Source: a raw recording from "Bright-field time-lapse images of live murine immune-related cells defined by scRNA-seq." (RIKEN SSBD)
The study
The depositors filmed single live mouse cells, then isolated each with an automated cell picker and assigned its type by single-cell RNA sequencing. One set covers three cell lines (T cell, leukemia, hematopoietic progenitor); the other covers primary blood CD4+ T, CD8+ T and B cells.

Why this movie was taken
It is one recording of many in a collection pairing label-free movies with sequencing-defined cell types; it was not chosen for any event. This cell was assigned to the hematopoietic progenitor line; imaging as a mixture of the three lines is inferred from the file name. Greyscale transmitted light, one focal plane, 20x objective; brightness is optical contrast and depends on focus, not a reporter. 30 frames, 1 min apart, 0 to 29 min. The field is a 32 x 32 µm crop, enlarged 4x (0.08 µm per pixel as shown), with fixed contrast and no frames dropped or averaged. The crop appears re-centred on the cell (inferred), so travel across the dish cannot be read. No treatment or stimulus is recorded; medium, temperature and substrate are unknown.

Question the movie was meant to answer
What do the outline, size and internal texture of a live cell of this type look like over about half an hour, and do they change?

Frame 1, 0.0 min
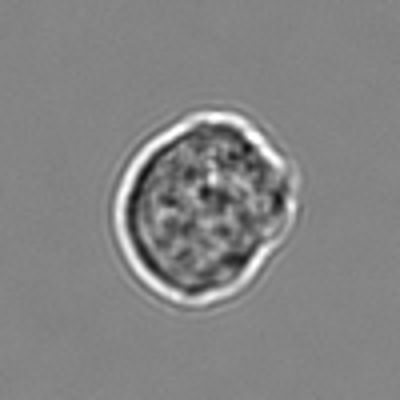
This hematopoietic progenitor-line cell is rounded but not smooth: its cortex is holding a compact, slightly elongated body while one side bulges outward. The cell measures roughly 15.5 to 16 µm along its long axis and 13.5 µm across the narrowest direction. Most of its margin is continuous, but on one flank a shallow protrusion about 6 to 7 µm wide pushes out where the refractile edge thins, and it ends at a small notch. This could be a bleb, where membrane lifts off or pushes through a weakened actomyosin cortex, or an actin-driven ruffle. A single frame cannot decide, though the dark material inside it suggests that cytoplasm already fills it.

Progenitor lines of this kind generally grow in suspension as blast-like cells, with a large nucleus, a thin cytoplasm and a contractile cortex that sets their shape. Here the interior is mottled with refractile granules, probably mitochondria, vesicles and perhaps chromatin texture; no nuclear border can be resolved without a label. The intact, refractile edge and well-defined texture suggest a living cell with its membrane sealed, and I see no cleavage furrow.

With no recorded stimulus, the recording tests baseline behaviour: whether the bulge retracts, persists or moves around the cortex, and whether size and granularity hold steady over half an hour.

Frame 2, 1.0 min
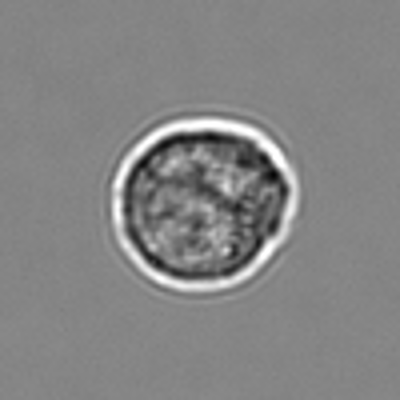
The cell rounds up by drawing in its long ends, while the bulging flank reseals and smooths into a blunt corner. The long axis shortens from about 16 to 14.5 µm, but the width across the bulge stays near 15 µm, so the bulge has changed form more than it has been pulled in. Its thinned edge is now a nearly continuous refractile margin, with a slight indentation where the notch was. In other cells, blebs grow within tens of seconds and can then be drawn back by an actomyosin cortex that re-forms under the detached membrane (PMC9337749). Resealing of the edge fits the start of such a repair, but a folding ruffle, or a bulge turned partly out of view, would look similar.

The projected area is almost unchanged, so cytoplasm has been redistributed rather than lost. Granules have rearranged throughout, with fine ones now in a curved row just inside the former bulge, perhaps marking where organelle-rich cytoplasm meets the protrusion. Cell rotation or a focus shift, suggested by the thicker rim, could explain much of this reshuffling.

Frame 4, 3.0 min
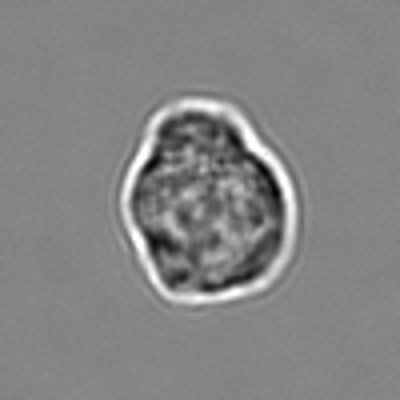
The cell has broken its round shape and is pushing out a broad lobe of cytoplasm, about a quarter turn from the flank where the earlier bulge was drawn in. By 2.0 min this side was a blunt hump with one flattened shoulder. A minute later it is a cap about 8 µm wide and 4 µm tall, pinched on both sides, and the cell has lengthened from about 14.5 to 16.5 µm. A smaller, angular bulge sits near the opposite end below another indentation.

Mottled material fills the lobe, so cytoplasm and probably organelles have moved in. Cortical contraction at the shoulders, driving cytoplasm toward a weaker or newly growing patch, would explain this; actin polymerisation at the tip may contribute. The main round body may be held open by the nucleus, though no border shows. The off-centre, broad neck does not look like a cleavage furrow. The rounding at 1.0 min was therefore transient, but rotation could still account for the apparent change of site.

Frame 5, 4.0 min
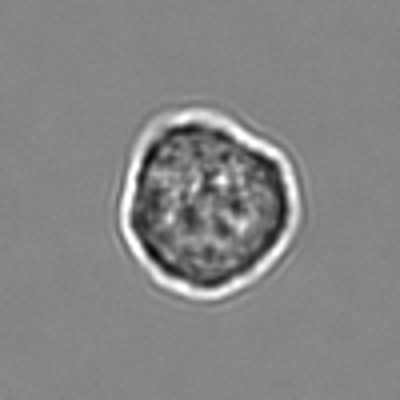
The cell has taken most of its lobe back into a rounder body within a minute, so this protrusion, like the first, is short-lived. Its length falls from about 16.5 to 15 µm while its width stays near 14 µm. The lobe's tip moves in by only about 1 µm; much of the change comes from the neck, where one pinched shoulder has filled out. The other shoulder still carries a shallow notch beside a blunt corner, and the angular bulge at the opposite end has been smoothed away.

This pattern suggests that the cortex relaxed at the neck, letting cytoplasm spread back into the body, while actin and myosin probably pulled in the tip. Loss of the neck without separation further weakens any reading of it as a division furrow. Granules are again spread through the body, with a few compact bright ones near the centre, but rotation or refocusing could produce both that pattern and some of the apparent retraction.

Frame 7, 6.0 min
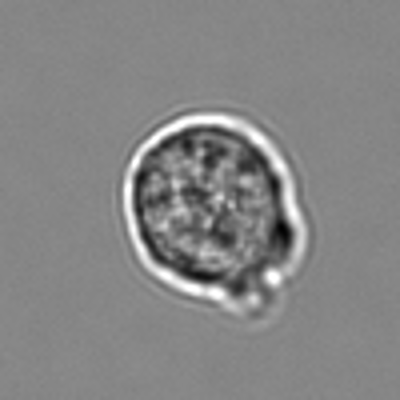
The progenitor cell finishes rounding, then its surface opens into a new, more irregular protrusion, so retraction was a pause between shape changes. By 5.0 min the notch and blunt corner have smoothed into a nearly circular outline about 14 to 14.5 µm across, with only a thinned stretch of margin on one side. Within the next minute the cell extends a low, uneven protrusion there, roughly 8 µm wide at its base and 2 to 3 µm tall.

Unlike the broad lobe at 3.0 min, this one has a faint, broken edge, dark pockets near its base and compact bright spots about 1 µm across. Its thin, folded look fits an actin-driven ruffle better than a single smooth bleb, though a cluster of small blebs or a partly out-of-focus protrusion is possible. The spots could be membrane folds or vesicles. The granular body keeps a rounded border behind it, so most of the organelles, and probably the nucleus, have stayed out of the protrusion.

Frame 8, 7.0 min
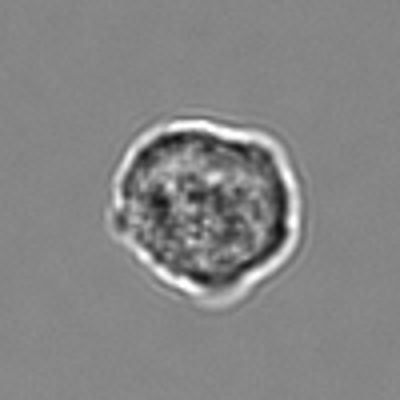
The progenitor cell has drawn in most of its ragged protrusion within a minute and now deforms at several smaller sites at once. Its longest dimension drops from roughly 17 to 15 µm, and the flank that carried the folds is now a smooth margin. A low, faint-edged cap about 4 µm wide remains nearby, either a remnant of that protrusion or a new bulge beside it. About a third of the way around the cell, a small knob 1 to 2 µm across has appeared, and a shallow dent marks the far side.

The bright spots in the protrusion vanished along with it, which favours transient membrane folds over vesicles, though a focus change could also hide them. The angular outline suggests that cortical tension has become uneven around the cell: contracting stretches probably flatten the margin while weaker patches bulge. The knob looks like a small bleb, but cell rotation could have brought it into view. The body stays granular and its edge refractile, with no sign of swelling or rupture.

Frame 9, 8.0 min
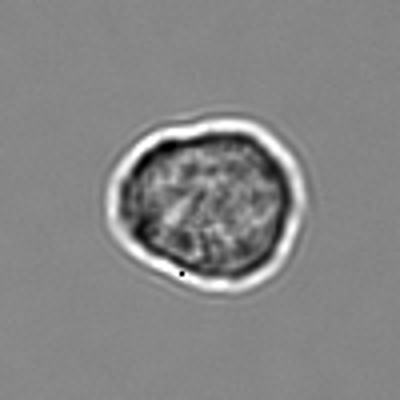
The progenitor cell loses both small protrusions as separate features within a minute, and its surface is now continuous, though still not round. The faint-edged cap has been drawn in. The knob, by contrast, has no counterpart pulled inward: the margin there lies as far out as before, and the neighbouring cortex has moved out to meet it, leaving a blunt oval end. The cell is about 14 µm across its short axis and 16 µm along its long axis, with little change in projected area.

The cap's loss fits a bleb or small ruffle being pulled in as the actomyosin cortex re-forms beneath it. At the knob, cytoplasm probably spread into a wider stretch of yielding cortex, though rotation could have carried the knob out of profile. Tension probably remains uneven, because one flank is flattened and a shallow dent persists. The dent lies about 3 to 4 µm from the one seen at 7.0 min, so either the contracting patch has shifted or the cell has rotated.

The granules look coarser, and a streak about 3 µm long has appeared inside. With the rim thicker too, a focus change is likely, so organelle rearrangement cannot be claimed. The sharp black dot on the rim looks like a pixel artefact, not a granule.

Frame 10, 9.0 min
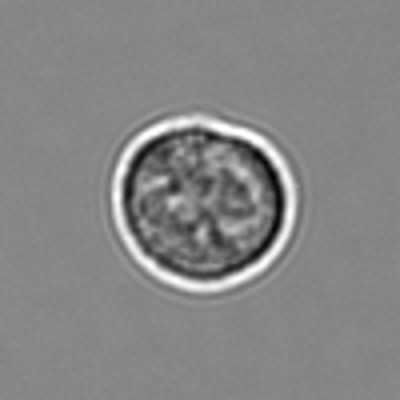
The progenitor cell rounds up again as its cortex evens out the tension that had flattened one side. Its long axis shortens from about 16 to 15 µm while its short axis stays near 14 µm. The flattened flank bows outward and the blunt end beside it draws in, as expected if actomyosin contraction becomes more uniform and cytoplasm spreads back toward the flank. The slightly smaller outline does not show volume loss, since the cell may have become taller.

Rounding is incomplete: a low corner with a shallow dent beside it remains, about 3 µm from the previous dent. It could be a fresh local contraction or the same dent carried round by rotation. This is the third near-round state, after 1.0 and 5.0 min, so the cell keeps returning to a sphere between protrusions, though three cases cannot establish a rhythm.

The 3 µm streak is no longer where it was, but a shorter bright streak, about 2 µm long, lies nearer the margin on the same side. It may be the same structure moved and turned, or a different one, because the rest of the texture cannot be matched. Coarse patches now include a darker area partly bordered by a bright arc. This could be nuclear or vesicular structure, but rotation or refocusing could also reveal it.

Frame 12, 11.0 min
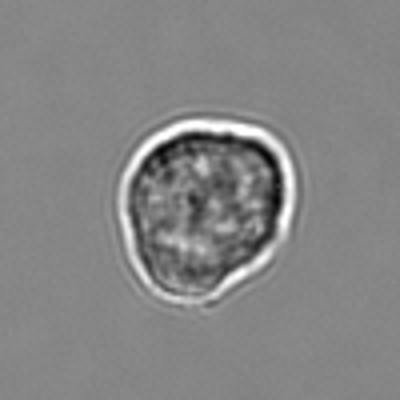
The progenitor cell finishes contracting, then breaks symmetry again, pushing cytoplasm into a broad, blunt lobe as the neighbouring flank draws in. By 10.0 min the dent beside the low corner has smoothed out and the body is compact, about 14 by 13.5 µm, with only one side slightly flattened and cornered. Within the next minute that region becomes a straight to slightly concave stretch about 7 µm long. The lobe grows beside it, about 6 to 7 µm wide, and the cell elongates to roughly 16 by 13.5 µm.

This pairing suggests local actomyosin contraction displacing cytoplasm toward a more yielding cortex, much as at 3.0 min, though actin growth at the tip could contribute. Granules extend into the lobe, so it is not an empty membrane blister. The inward bend is on one side only, which does not suggest a cleavage furrow. The lobe's thinner rim could mean a flatter edge there, or a tilted cell.

The darker area bordered by an arc at 9.0 min does not persist as a recognisable unit, so it cannot be taken as the nucleus.

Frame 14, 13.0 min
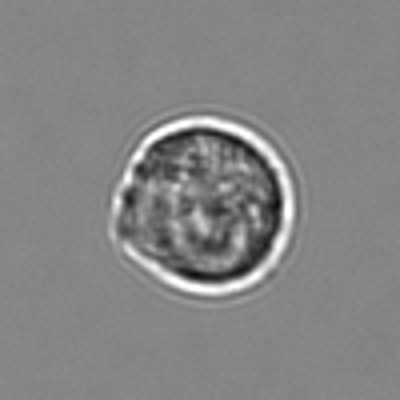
The progenitor cell pulls in most of its broad lobe within a minute, but one edge of it persists as a thin corner before the cell settles on a single wedge-shaped bulge. At 12.0 min the body is polygonal, about 13.5 to 15 µm across, with blunt corners joined by flattened stretches, as expected if cortical contraction is patchy. Most of the lobe's margin has moved in by nearly 1 µm, yet a faint fold of membrane still stands out at its former edge, so the lobe probably narrowed and thinned rather than withdrawing evenly. By 13.0 min most of the margin has relaxed into a smooth arc, and the deformation is confined to one flank, where a low wedge about 5 to 6 µm wide rises beside a straightened edge.

The wedge has a thin rim and a row of dark pockets 2 to 3 µm apart at its base, much like the ragged protrusion at 6.0 min. That suggests a ruffle or small merging blebs rather than another broad lobe. Its peak lies about 4.5 µm along the margin from the faint fold and may have grown from it, though rotation leaves this uncertain.

A U-shaped arc about 6 µm wide now shows inside. It might be a nuclear contour, but it appears only here, alongside a likely focus change.

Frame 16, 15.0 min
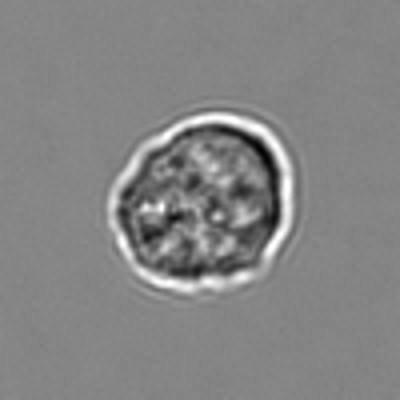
The progenitor cell draws in its wedge, then puckers at several places at once, so deformation confined to one flank gives way to deformation around much of the cortex. By 14.0 min the body is compact, and only a low, thin-edged cap about 5 to 6 µm wide remains on that flank, beside a flattened shoulder. A minute later the same side is a broad, blunt hump bordered by a shallow concave stretch, while a small notch and a faint-edged corner have appeared on the far margin.

Patchy actomyosin contraction probably indents some stretches and lets weaker ones bulge, as at 7.0 and 12.0 min. The cell lengthens from about 14.5 to 15.5 µm while its short axis stays near 14 µm, and its projected area grows by about 7%. One plane cannot tell whether it has flattened slightly or only shifted in focus.

The U-shaped arc was gone by 14.0 min, which weakens its reading as a nuclear contour. Coarser patches now fill the body, including a bright pair near the hump; these could be clustered vesicles, but the softer rim makes refocusing or rotation equally plausible.

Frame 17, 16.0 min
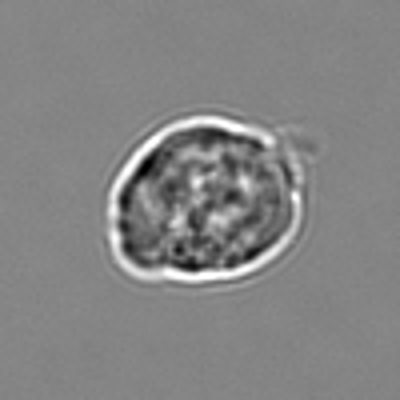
The progenitor cell smooths away most of its puckers and concentrates its activity on the side opposite the former hump, where it extends a thin, ragged protrusion. The concave stretch beside the hump has filled into a smooth arc and the body is now oval, about 15.5 by 13 µm. On the active side the refractile edge is interrupted for roughly 4 µm, and a faint wisp reaches about 2 µm beyond it.

The wisp lacks granules, and the body keeps its size and texture, so a thin ruffle or membrane fold is more likely than rupture. It resembles the protrusion at 6.0 min and is probably actin-driven, although a small bleb seen partly out of focus could look similar. A faint arc runs about 1 µm inside the same margin; it may be cortex left behind by lifted membrane, or only an optical fringe.

A low bulge beside a slight step persists at the opposite end. The bright pair is gone, so it was not a stable landmark; rotation or refocusing may have hidden it.

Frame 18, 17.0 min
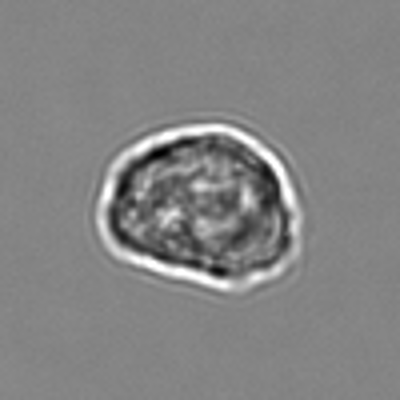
The progenitor cell withdraws its ragged wisp and reseals the refractile edge there, while its cortex flattens elsewhere into a wedge. The body stays granular and lengthens only slightly, to about 16.5 by 13 µm, so closure without swelling or loss of contents supports a ruffle or small bleb over rupture at 16.0 min. One flank is now nearly straight for about 9 µm and ends in a new corner with a shallow dent beside it, probably where cortical contraction meets a more yielding patch.

The thinned edge and the arc just inside it have both shifted about 3 µm along the margin, and the low bulge opposite seems to have moved the same way round, broadening into a blunt end. Several bright internal patches keep roughly the same arrangement but shift in that direction too. A modest rotation of the whole cell, perhaps 20°, probably explains these shifts; the new corner needs real deformation. The arc's persistence makes a structure behind the margin, such as a membrane fold or cortex, somewhat likelier, though an optical fringe could also follow a thin edge.

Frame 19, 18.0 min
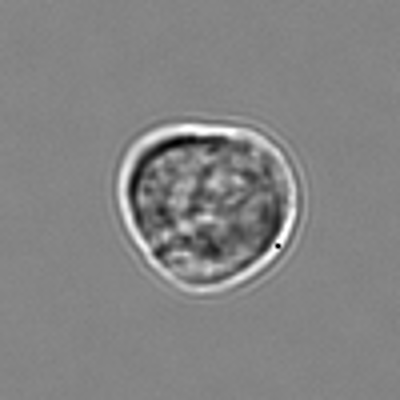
The progenitor cell pulls in its elongated end and becomes compact again: its long axis shortens from about 16.5 to 14.5 µm while its short axis stays near 13.5 µm. The straight flank, dent and sharp corner of 17.0 min give way to a smooth margin with one blunt taper, where two flattened stretches meet. The taper lies about 3 µm from the old corner, so it may be that corner softened or carried round by rotation. More even actomyosin tension probably drives the rounding, with the taper marking where the cortex has yet to relax. Projected area falls by roughly a tenth, which is compatible with a taller cell of unchanged volume.

The formerly thinned edge is now refractile, but a stretch of about 3 to 5 µm next to it has become thin and faint. The margin is unbroken throughout, which further supports an intact membrane, yet the weak-edged region has shifted rather than disappeared. The clear arc beneath the former thin edge has gone, favouring a transient fold or an optical fringe over a lasting structure. The bright patches used to infer rotation can no longer be matched with confidence, so neither further turning nor organelle movement can be measured here.

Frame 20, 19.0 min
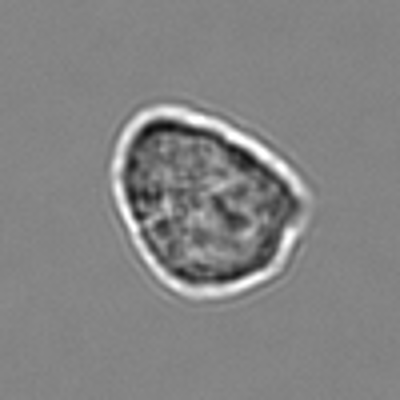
The progenitor cell ends its compact phase and turns angular within a minute, lengthening from about 14.5 to 17 µm while its short axis stays near 13.5 µm. One formerly arched flank is now nearly straight for about 10 µm, and the blunt taper of 18.0 min has widened into a rounded end. Contraction along that flank probably helps push cytoplasm toward both ends. Because the cell lengthens without narrowing, its projected area rises by about 15%; it has probably also become flatter, although tilt or a focus change could add to this. The shape resembles the wedge of 17.0 min, so the intervening rounding was only a pause, though rotation leaves open whether the same patch of cortex is contracting.

At one end of the flank, a pointed corner pushes out beside a sharp notch, and the refractile edge fades for about 3 µm. Darker cytoplasm reaches into the corner, so a small bleb or the base of a ruffle is likely; the intact, granular body argues against rupture.

A dark, wedge-shaped patch about 3 µm long now shows inside, but the whole texture has changed too, so rotation or refocusing could have revealed it.

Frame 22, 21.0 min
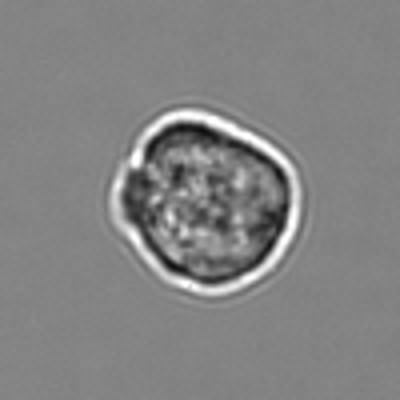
The progenitor cell withdraws its pointed corner and, on the opposite side, pushes out a compact bulge, so the yielding part of its cortex appears to switch sides. By 20.0 min the corner has softened into a rounded, thin-edged cap, and the cell has shortened from about 16.5 to 14.5 µm as a blunt triangle with a shallow dent in its base. By 21.0 min the cap side is a smooth refractile arc, while a slight shoulder opposite has become a bulge about 5 µm wide and 1 to 1.5 µm tall, with an abrupt step at one edge.

The bulge is darker and more even than the body, and bright granules stop at its base. This fits an early bleb, with fluid cytoplasm lifting membrane faster than organelles or a rebuilt cortex can follow, though a tilted fold is possible. The straightened flank keeps its orientation throughout, so simple in-plane rotation is unlikely to explain the switch. The dark internal wedge has not persisted.

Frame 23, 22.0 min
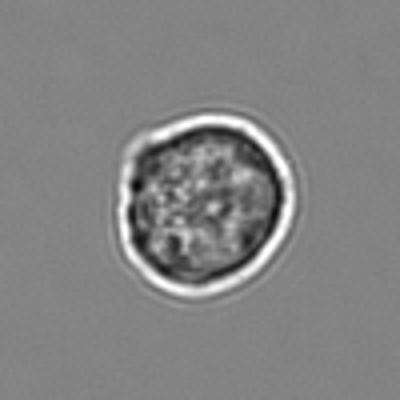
The progenitor cell flattens its compact bulge within a minute and becomes rounder, shrinking from about 15.5 to 14.5 µm along the axis through the bulge. The abrupt step has gone, leaving a nearly straight margin with a slight dent, and bright granules come closer to the edge. Short-lived bulging and then refilling with granules fits the bleb reading: a rebuilt actomyosin cortex probably pulled the membrane back, though a tilted fold turning out of view would look similar.

A low, thin-edged shoulder about 3 µm wide now sits a few micrometres along the margin. It could be the bleb's remnant or a new weak patch. The coarse internal pattern is still recognisable and has turned the same way round as the shoulder, but by only about 5 to 10°, or roughly 1 µm at the margin. In-plane rotation therefore explains little of the shoulder's displacement, the loss of the step or the arching of the straight flank; the cortex itself has changed shape. The edge stays sealed, and the smaller outline does not establish volume loss.

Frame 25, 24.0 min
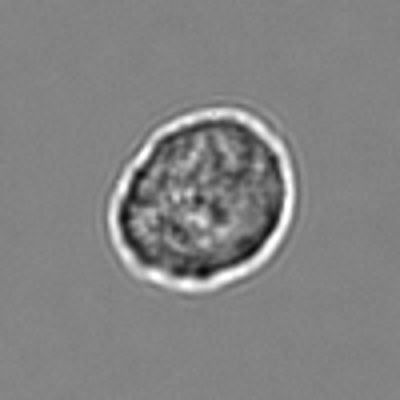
The progenitor cell first sharpens its shoulder into a point, then spreads it into a broad blunt end, so cortical yielding continues on the flank of the 21.0 min bulge. At 23.0 min the low shoulder is a pointed, thin-edged corner between two flattened stretches, probably where contracting cortex on either side meets a weaker patch. A minute later the point has gone. The margin there is nearly straight to slightly concave for about 5 µm, and the cell is an oval of about 16 by 13.5 µm whose blunt end lies further along the margin.

Granules fill this end, so it contains body cytoplasm rather than forming a clear bleb. Contraction beside it probably displaced cytoplasm there, as at 11.0 min. The yielding site now moves back the opposite way round from its shift at 22.0 min and passes the place where the bulge stood. Between 23.0 and 24.0 min it moves by roughly 55°, while the coarse internal pattern, though only faintly matched, shows almost no turn. That favours changing cortical tension over whole-cell rotation. A small dent now marks the margin beside the blunt end, and the edge remains sealed.

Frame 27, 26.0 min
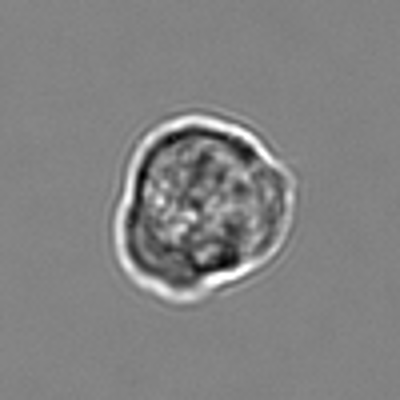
The progenitor cell first turns angular, then partitions its edge into two granule-poor bulges, so its cortex yields at two sites at once. By 25.0 min the blunt end persists but the margin beside it has sunk into a shallow dent, and a thin-edged corner has formed on the opposite flank. A minute later the blunt end is a smooth lobe about 9 µm wide and 3 µm deep, bordered by two dents. The corner has broadened into a cap about 8 µm wide, and a straight, dark-lined stretch lies between them.

The granules that filled the blunt end at 24.0 min now stop short of the lobe's edge. Its outline has advanced little, so contraction at the dents, with organelles held back, probably contributes as much as outward blebbing. Arcs inside both bulges could be old cortex left beneath lifted membrane, or optical fringes. Tilt or refocusing could also clear the granules. The cell still spans about 14 to 15 µm and remains sealed.

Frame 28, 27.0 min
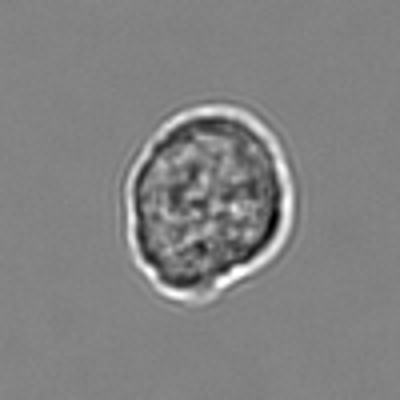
The progenitor cell takes both bulges largely back into its body, and cortical yielding narrows to a single small site. The 8 µm cap is now part of a smooth arc with a strong refractile edge, and the 9 µm lobe has shrunk to a blunt knob about 4 to 5 µm wide and 1 µm tall. The knob sits where the lobe's tip was, beside the same dent, so it is probably a remnant, with an edge that still fades for about 1 µm.

Granules again reach close to the margin in both former bulges, and the arcs inside them have gone. This fits a cortex rebuilt under the membrane and cytoplasm refilling the space, although refocusing or tilt could do the same. The cell has also become an oval of about 16 by 13.5 µm, its end opposite the knob bowing out smoothly; contraction along the flanks probably displaced cytoplasm there. A faint streak about 3 µm long under that end may be a fold or an optical fringe.

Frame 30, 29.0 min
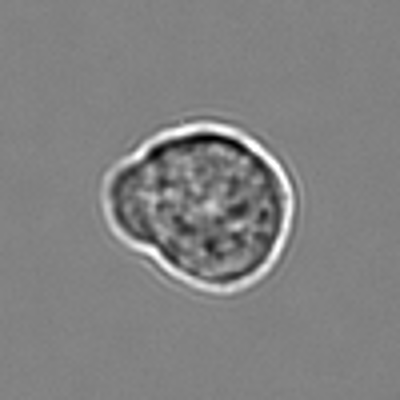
The progenitor cell absorbs its last knob into an angular body, then pushes out a new broad lobe on another flank. By 28.0 min it is a blunt polygon about 13.5 to 15 µm across, with the knob site reduced to a soft-edged corner and the refractile edge thinned for about 6 µm on a nearby flank. A minute later a lobe about 7 to 8 µm wide and 3 µm deep projects from that thinned stretch, pinched at both shoulders, so a weakened cortex probably gave way there as contraction drove cytoplasm in. The soft corner lay about 9 µm further round, so it is a less likely source unless the cell turned by most of a quarter.

Mottled material enters the lobe, while a curved line at part of its base continues the body's contour. In other cells, old cortex can remain as an actin scar after the membrane detaches (PMC9037949); here the line could be such a remnant, the nuclear margin or an optical fringe. The off-centre neck resembles 3.0 min and does not suggest division.

The recording ends before any retraction. Over half an hour this cell repeatedly remodels its outline, often within a minute, yet stays about 13 to 17 µm across, granular and sealed. That fits sustained cortical activity, although its molecular drivers are not visible.

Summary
This hematopoietic progenitor-line cell keeps reshaping its surface while remaining granular, sealed and about 13 to 17 µm across. An actomyosin cortex under uneven tension probably drives this: contracting stretches flatten or indent, weaker patches yield, and a rebuilt cortex pulls the membrane back. Actin growth may add the thinner protrusions. Neither actin nor myosin is labelled.

The flank bulge at 0 min resealed into a blunt corner by 1 min and was gone by 2 min. Broad lobes containing mottled cytoplasm formed at 3, 11 and 29 min; the first two were mostly withdrawn within a minute, the second leaving a thin corner at its edge, and the movie ends with the third still out. Thin, ragged protrusions appeared at 6 and 16 min, with a similar wedge at 13 min. Granule-poor, bleb-like bulges appeared at 21 and 26 min. Between these, the cell became compact or nearly round, notably at 1, 5, 10 and 18 min, or puckered at several sites, as at 7 and 15 min. I saw no division, rupture or progressive swelling.

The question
The movie answers this partly. For outline, the answer is clear: this cell is a rounded body whose margin changes from minute to minute, as the frames at 0, 3, 6, 18, 21 and 29 min show. Projected area swings between about 150 and 180 µm², with jumps of up to about 15% in a minute, as at 19 min. The last ten minutes average about 4% smaller than the first ten, but the refractile rim weakens as well, so this may be focus; volume cannot be read from one focal plane. The interior stays coarsely granular from start to end. Its pattern usually reshuffles beyond recognition within a minute, so single granules cannot be followed and real organelle movement remains unresolved. A few intervals are exceptions: the whole pattern turned by about 18° from 16 to 17 min, about 6° from 21 to 22 min and hardly at all from 24 to 25 min. One cell cannot show what is typical of this line or distinguishes it from the other cell types; other cells of this line in the collection also show corners and small bulges, but are smaller.

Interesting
1. The cell makes protrusions with different contents: granular lobes (3, 11, 29 min), granule-poor bulges (21, 26 min) and thin ragged edges (6, 16 min). These may be cytoplasmic lobes, blebs and ruffles, or stages or views of one process. Confidence in the differences is moderate, in the mechanisms low. Imaging labelled membrane and actin every second, with myosin II or Arp2/3 inhibited, would test this.

2. Protrusions form on several flanks without one lasting front, and near-round states recur. This could mean a contractile cortex without stable polarity. From 21 to 22 and 24 to 25 min the margin changed while the interior barely turned, so at least there the cortex itself was reshaped. Confidence is moderate for recurrence and for these two intervals, and low for site elsewhere, because the cell does rotate at times. Tracking a nuclear and a surface landmark in 3D would separate the two.

3. At 29 min a curved line at the lobe base continues the body's contour. It could be old cortex, like the actin scars left under blebs in Dictyostelium (PMC9037949), or the nuclear margin holding organelles back, or an optical fringe. Confidence is low. DNA and actin labels with focal stacks would decide.

